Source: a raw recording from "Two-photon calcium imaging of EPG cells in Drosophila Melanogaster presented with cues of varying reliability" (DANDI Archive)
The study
The authors image EPG head-direction (compass) neurons in head-fixed Drosophila walking on an air-supported ball, with a stripe and/or wind as direction cues, to study how cue reliability shapes the head-direction signal and how cues are combined and learned.

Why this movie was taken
One of many recordings, not selected for its content. Adult female, fly 68, 60D05/GCaMP7f; GCaMP7f brightens with calcium, a proxy for activity. A bright stripe rotates in open loop, independent of the fly's turns; its speed, direction and position are not recorded. The protocerebral bridge, a row of glomeruli in which each half maps the full circle of directions, runs across the frame. Top: two-photon fluorescence. Bottom: rise above each pixel's 20th percentile (leftover brain movement also shows). Mean of 12 planes, two volumes averaged per frame, smoothed, rigid motion correction; 138 frames, 0-29.88 s, about 0.22 s apart. No scale; view may be rotated or mirrored. Cumulative heading in degrees, every 1 s, 0-27 s: 0 -12 -31 -55 -56 -56 -56 -56 -56 -56 -31 -30 -35 40 42 98 106 84 71 63 91 99 109 124 115 100 89 92.

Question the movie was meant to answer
How, if at all, does EPG activity across the bridge change over time while the stripe rotates independently of the fly's turns?

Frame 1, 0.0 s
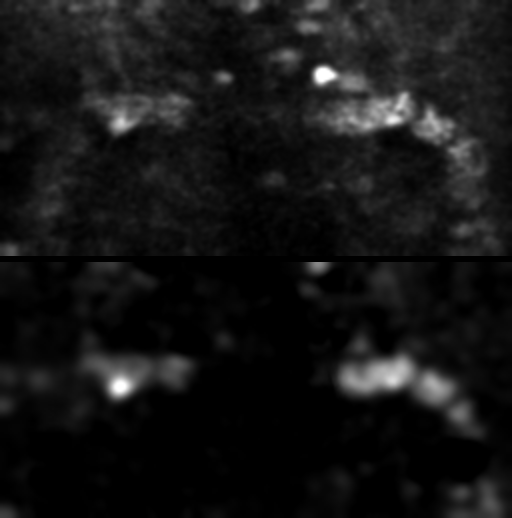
EPG neurons form the fly's compass. From other work, each receives input in one wedge of the ellipsoid body and sends an axon to one glomerulus of the protocerebral bridge. Local excitation and broad inhibition, partly through Delta7 neurons in the bridge, confine activity to a single bump on the ring, which appears in the bridge as two bumps, one per half. PEN neurons push the bump when the fly turns, while visual ring neurons pin it to landmarks through plastic inhibitory synapses. Normally these cues agree. Here the stripe rotates regardless of the fly's turns, so self-motion and vision can conflict, and the bump may follow either, compromise, or weaken.

At the start, the compass already holds a localized signal in both halves. GCaMP7f is raised across several neighbouring glomeruli in one half, extending from its middle toward its lateral arm, and across a shorter, dimmer stretch in the other. An intense spot on the margin of the dimmer stretch does not fill a glomerulus and is probably tissue displaced by brain movement rather than EPG activity. The medial glomeruli are quiet, as expected if inhibition is restricting the bump. The compact bright spots just outside the bridge are probably EPG cell bodies. The unequal halves could reflect uneven expression or imaging depth. The heading log shows a slow turn beginning, but one frame cannot reveal which cue the bump follows.

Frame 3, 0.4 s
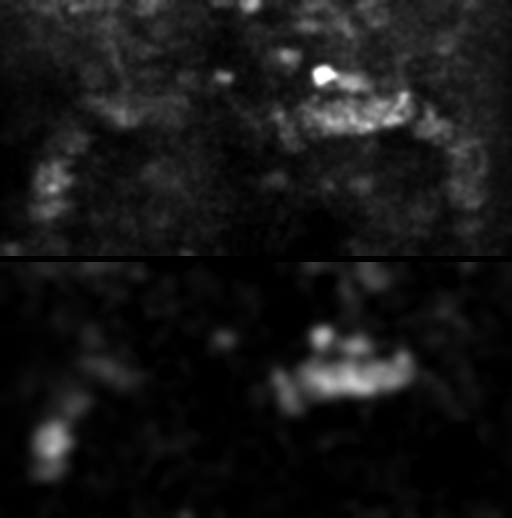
The compass bump is moving along the ring. In the half with the stronger signal, GCaMP7f falls in the lateral arm while glomeruli nearer the midline, quiet before, brighten. In the other half, the middle glomeruli dim and the lateral arm lights up. Activity thus travels toward the midline in one half and away from it in the other, the same direction along the bridge. That is how a single ring bump should appear when it rotates, and it argues against separate fluctuations in each half.

The lateral arm is already bright at 0.2 s while its old partner is still fading, probably because calcium decays slowly. Brain movement may exaggerate the first step, but the shift continues to 0.4 s.

The bump appears to move by at least a glomerulus, roughly 45° if eight span the circle, whereas the log gives only 12° of turning over the whole first second. Visual drive from the stripe could account for the excess, but its position is unknown, and a delayed response to an earlier turn remains possible.

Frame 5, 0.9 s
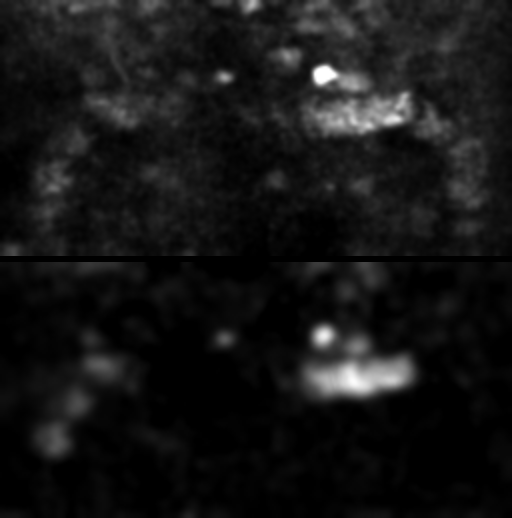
The compass bump has reversed and is edging back along the ring. In the stronger half, the medial-most active glomerulus goes dark by 0.9 s while the middle glomeruli brighten. In the other half, the lateral arm dims steadily and glomeruli nearer the midline gain some signal. Both halves again shift the same way along the bridge, so one ring bump is probably moving, by about a glomerulus or less. It does not reach the lateral arm it left in the stronger half.

The fading sites dim over roughly half a second, so EPG firing there may have stopped earlier, with calcium clearance trailing behind.

The sparse log shows only a small net turn and cannot exclude a brief reversal. The reversal weakens my earlier suggestion of a sustained visual pull. The first jump may instead have been an overshoot, perhaps exaggerated by brain movement, that recurrent excitation and inhibition then corrected.

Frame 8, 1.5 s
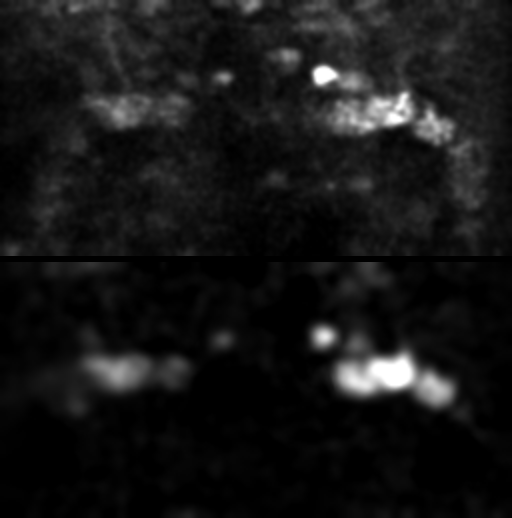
The compass bump keeps rotating in its reversed direction, now as a smooth progression. In the stronger half, GCaMP7f builds toward the lateral side of the active stretch, then the next glomerulus at the bend lights up by 1.3 s, while the medial end fades and is nearly dark by 1.5 s. In the other half, the lateral arm fades and glomeruli closer to the midline switch on in turn. This stepwise handover fits a bump pushed to its neighbours, with inhibition silencing the trailing side.

The bump also strengthens in both halves, so EPG firing has probably risen, although expression differs between glomeruli.

The bump moves about one glomerulus, roughly 45°, in 0.6 s, whereas the log shows only 19° between 1 and 2 s. PEN drive from the turn may contribute, and the stripe could add to it. Sustained motion weakens my idea of a brief correction after an overshoot, though the bump may still be returning to its starting position.

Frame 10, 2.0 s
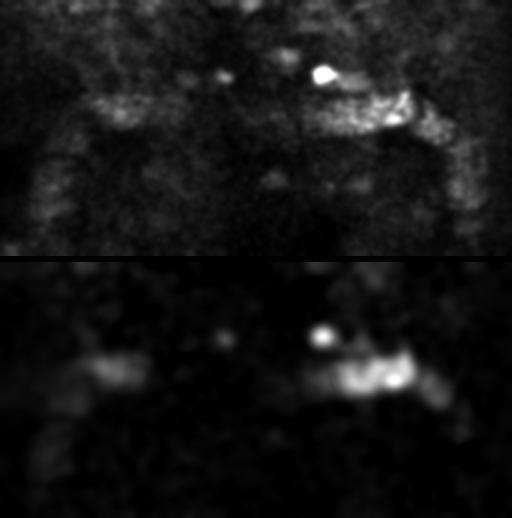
The compass bump has turned back again, now moving in the direction of its first jump, and it is weakening. In the stronger half, GCaMP7f at the lateral bend fades from 1.7 s, the neighbouring peak dims by 2.0 s, and weak signal returns at the medial edge. In the other half, the medial-most active glomerulus goes dark while the lateral arm gains a faint signal. The matched shifts again suggest rotation of one bump, by probably less than a glomerulus. Faint signal in the stronger half's lateral arm does not fit that shift and may be residual brain movement.

The sampled heading runs steadily one way from 0 to 3 s, so PEN drive from that turn alone should not push the bump both ways, unless brief reversals fell between samples. My suggestion of turn-driven motion is therefore weaker. Conflict between self-motion and stripe input could make the bump waver and lose strength, but a spontaneous drop in EPG firing is also possible.

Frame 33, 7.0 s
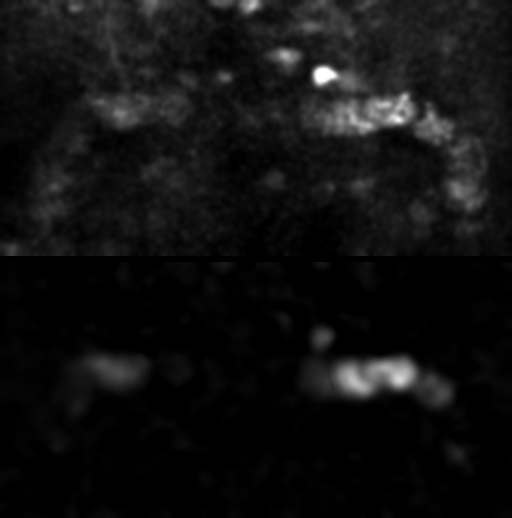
The compass bump is swinging to a steady beat, and keeps swinging while the fly stands still: the log holds at -56° from 4 to 9 s. About every 1.9 s, near 2.2, 4.1 and 6.1 s, GCaMP7f marks the stronger half's medial glomeruli and the other half's lateral arm. Activity then moves outward in the stronger half and toward the midline in the other, crossing about a third of the ring at roughly 140-160°/s, to the middle and bend.

The return is the telling part. By 2.2 s the bump has slipped backward. Near 3.9 and 5.9 s old and new sites glow faintly together, and the bump is then back at its start. The stronger half's lateral arm brightens weakly before these returns, but the other half's medial glomeruli stay nearly dark, so a completed turn is not shown. More likely the bump is pulled forward, then thrown back.

PEN input from walking turns cannot readily explain a beat that persists through stillness. Ring neurons driven by the moving stripe probably do: a stripe circling faster than the bump can follow would drag it forward, then pull it from the other side. Without stripe positions, an internal rhythm remains possible.

My first "jump" toward the midline and the reversals after it were probably phases of this swing.

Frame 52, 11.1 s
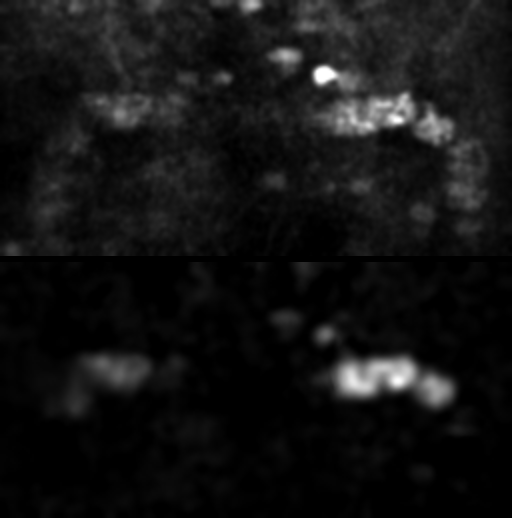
The compass bump repeats its swing twice at nearly the same pace, about 1.9 s, which favors a regular external driver, probably the stripe, over internal drift. It advances outward in the stronger half from 8.3 to 8.9 s and again from 10.0 to 10.9 s, by roughly 100-120° each time, although the log is still until 9 s and changes by only 1° between 10 and 11 s.

The two returns differ. From 7.2 to 7.9 s GCaMP7f slides back through the stronger half's middle into its medial glomeruli while the other half's activity retreats to its lateral arm. At the second return, the middle and bend hold until 9.4 s, then fade as the other half's lateral arm and the stronger half's medial glomeruli light up together by 9.8 s. The 9.6 s overlap of fading and emerging sites looks like a jump: new input probably excites one site while inhibition silences the other. In a ring model matched to experiments, small displacements slide and those beyond about 90° jump (PMC9286743), so one input could produce both.

The visible slide at 7.4-7.6 s strengthens the view that the bump goes back rather than around: the remaining glomeruli stay nearly silent through both returns. A stripe disappearing behind a display gap could also release the bump at this point.

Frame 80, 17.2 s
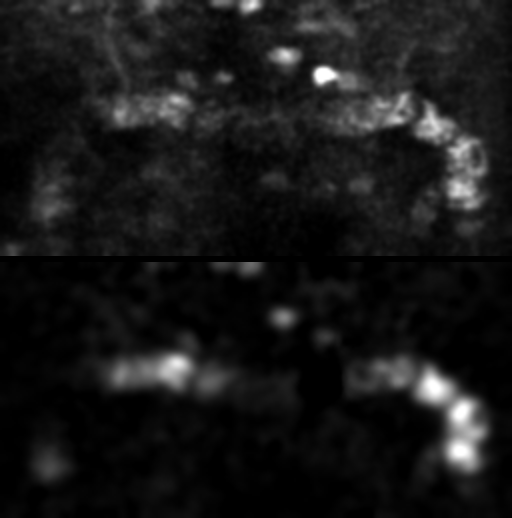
The compass bump breaks out of the sector it has been swinging in and, by the end, sweeps most of the ring. From 11.1 to 12.0 s it slides back as before, to the stronger half's medial glomeruli and the other half's lateral arm. Then, between 12.2 and 12.9 s, GCaMP7f becomes diffuse and reappears about half a ring away, in the stronger half's bend and lateral arm and the other half's more medial glomeruli, which had been nearly silent. The logged heading jumps 75° between 12 and 13 s, so PEN input from that turn may have helped move the bump, though the timing matches only once.

The 1.9 s beat persists in the new sector. The bump advances across the wrap point by 14.0 s and is back at the bend and arm by 14.6 s, through another diffuse moment that hides its route.

From 15.9 to 17.2 s it instead runs on, outward through the middle, bend and lateral arm of the stronger half, about 230° at roughly 180°/s, while the other half shifts toward the midline. Now EPG neurons fire enough along the way to carry a continuous bump. The fly has turned 114° net from 11 to 17 s and reverses after 16 s, yet this sweep keeps its direction, so the stripe probably drives it. The signal is brighter in both halves, possibly because walking raises EPG activity.

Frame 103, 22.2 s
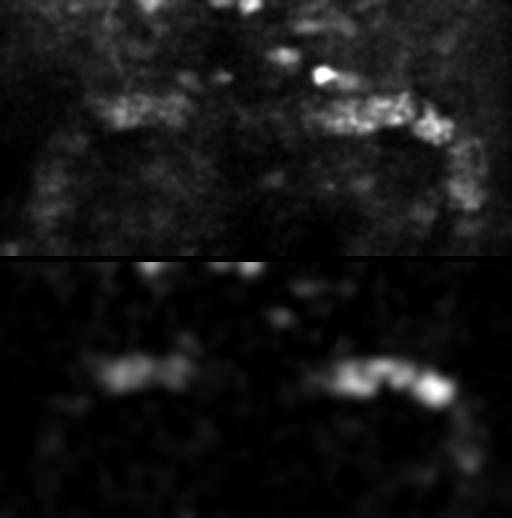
The compass bump stops making headway, swings in place for two beats, then runs forward again. The sweep carries on to the stronger half's lateral tip and the other half's medial glomeruli by 17.9 s, but from 18.1 to 18.5 s activity slides back toward the bend. It advances to the tip again by 19.6 s and is back at the bend and arm by 20.3 s. These swings cover only about 80-90° and give no net turn, while the 1.9 s beat continues. EPG activity remains strong there, so the bump has not collapsed; the driver has lost its grip.

The logged heading falls by 21° from 17 to 19 s, so PEN input could have opposed the sweep, but it then climbs 28° by 20 s without freeing the bump. Swinging also occurred while the fly stood still, so turning is not required to stall it.

From 20.9 s activity moves off again. By 21.4 s it straddles the wrap point, occupying the stronger half's lateral tip and medial glomeruli plus the other half's lateral arm. It creeps there until 22.0 s, then moves within about 0.2 s to the middle and bend, with the other half's middle lighting up in step.

Uneven ring-neuron synapses could make the bump stick at favored positions, though uneven stripe motion is also possible.

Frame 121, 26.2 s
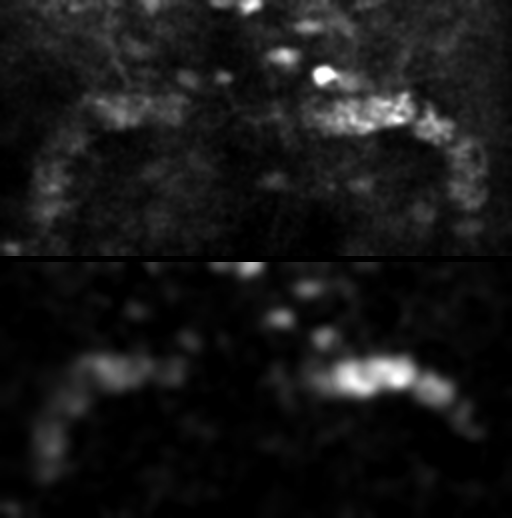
The compass bump makes one full forward turn, then slips back. From 22.2 s GCaMP7f moves through the stronger half's bend and lateral arm, straddles the wrap point by 23.1 s, lingers there until about 23.8 s, and returns to the middle and bend by 24.2-24.4 s, with the other half shifting in step. That takes about 2 s, so for this cycle the bump keeps pace with the 1.9 s beat.

The next cycle fails. Activity spreads into the stronger half's lateral arm by 24.6 s, but at 24.9 s old and new sites are lit together across much of the bridge, and by 25.1 s the bump sits in the stronger half's medial glomeruli and the other half's lateral arm. The other half's medial glomeruli barely light, so it probably skipped back over the middle rather than going around, though a very fast sweep averaged within one frame remains possible. The bump then holds until about 26.0 s, before advancing to the middle and bend.

The logged heading falls 35° from 23 to 26 s. That turn could have added to the slip through PEN neurons, but similar returns occurred during stillness.

The earlier pause at the bend is missing, which weakens my suggestion of fixed sticky positions there. The hold lasts almost half a beat, so if the stripe moves steadily, recurrent excitation may help the bump resist moving.

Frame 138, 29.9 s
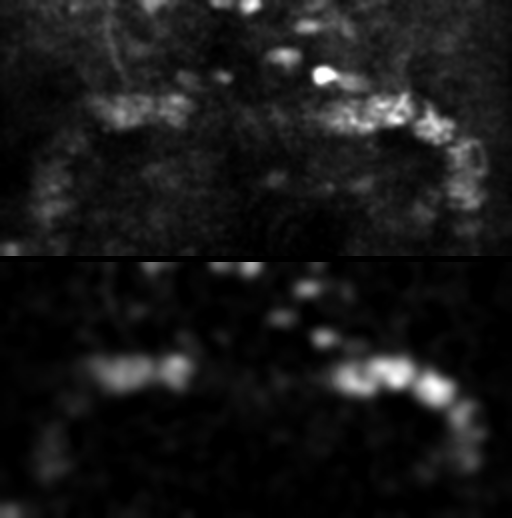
The compass bump slips back once more, then completes a full forward turn. From 26.4 to 27.0 s GCaMP7f withdraws from the stronger half's lateral arm and bend, through its middle, to its medial glomeruli, while the other half's activity retreats to its lateral arm. The retreat is visible step by step, so this cycle is a swing, not a turn.

From 27.3 s the bump moves forward, through the stronger half's middle, bend and lateral arm by 28.6 s, while the other half shifts toward the midline. Activity crosses the wrap point by 28.8 s and holds until 29.4 s. At 29.7 s the middle and bend of the stronger half rise together while its lateral tip stays bright, then the tip dims sharply by 29.9 s. This suggests a new site winning by inhibition, though a fast move averaged within one frame would look similar. The turn from 27.9 to 29.9 s takes about 2 s, again close to the beat.

Both halves peak together near 28.4-28.6 s, probably reflecting stronger EPG drive. A compact spot beside the bridge brightens and dims in step, supporting a tuned EPG cell body.

Full turns and failed ones thus alternate without the beat changing, as expected if a steady driver is only sometimes strong enough to carry the bump around. The heading log ends at 27 s and cannot test the last turn.

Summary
EPG neurons hold a heading estimate as one bump of activity on a ring, seen in the bridge as one bump per half. From other work, recurrent excitation and inhibition maintain it, PEN neurons shift it when the fly turns, and ring neurons tie it to visual cues.

A beat of about 1.9 s runs through the whole movie, but the bump circles only part of the time. From 0 to 12 s, including stillness (4-9 s), it swings: about a third of the ring forward (outward in the stronger half, toward the midline in the other), then back by a slide or jump, with almost no net turn in six beats. At 12.2-12.9 s, as the fly turns 75°, it moves about half a ring into a nearly silent sector and swings there. It sweeps most of a turn from 15.9 to 17.9 s, swings in place to 20.7 s, advances nearly two turns by 24.6 s, slips back twice (24.6-25.1, 26.4-27.0 s), then advances more than a turn by 29.9 s.

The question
EPG activity shifts rhythmically along both halves in matched directions. From 15.9 s it gains roughly three and a half turns in about seven beats; a few moves too fast for the sampling leave this count uncertain. The beat persists through stillness, so walking turns are not its source. Another recording of this fly and one of another fly share the 1.9 s beat, a third fly has a 5.7 s beat, and a wind-only recording lacks the 1.9 s beat. This points to the stripe, probably circling at about 190°/s. Its position is unknown, so lag and accuracy cannot be tested, nor whether it moves steadily.

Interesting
1. The bump seems driven but often not captured. A stripe too fast or too weak for the attractor would drag it forward, then pull it back once past the far side, giving swings at the stripe's rhythm and, with a better grip, full turns. Confidence is high for the swings, moderate for the cause. Test: log stripe position and slow the stripe; turns should replace swings.

2. Capture changes within half a minute. Full turns appear only after 15.9 s and still fail at times. In this fly's other recording, swings also give way to turns after about 12 s, though the fly hardly turned. Plasticity at ring neuron synapses or a change in arousal could strengthen the visual grip. Confidence is low, from two recordings. Test: repeat long exposures, and block plasticity.

3. The returns take two forms, slides (7.2-7.9, 26.4-27.0 s) and jumps (9.6 s). In a ring model, displacement beyond about 90° favors jumps (PMC9286743). Middle glomeruli look weak at 18.5 and 20.5 s because the bump was swinging in another sector, not because it collapsed. Confidence is high for the slides and the sector, moderate for jumps. Test: image faster and displace the stripe by set angles.

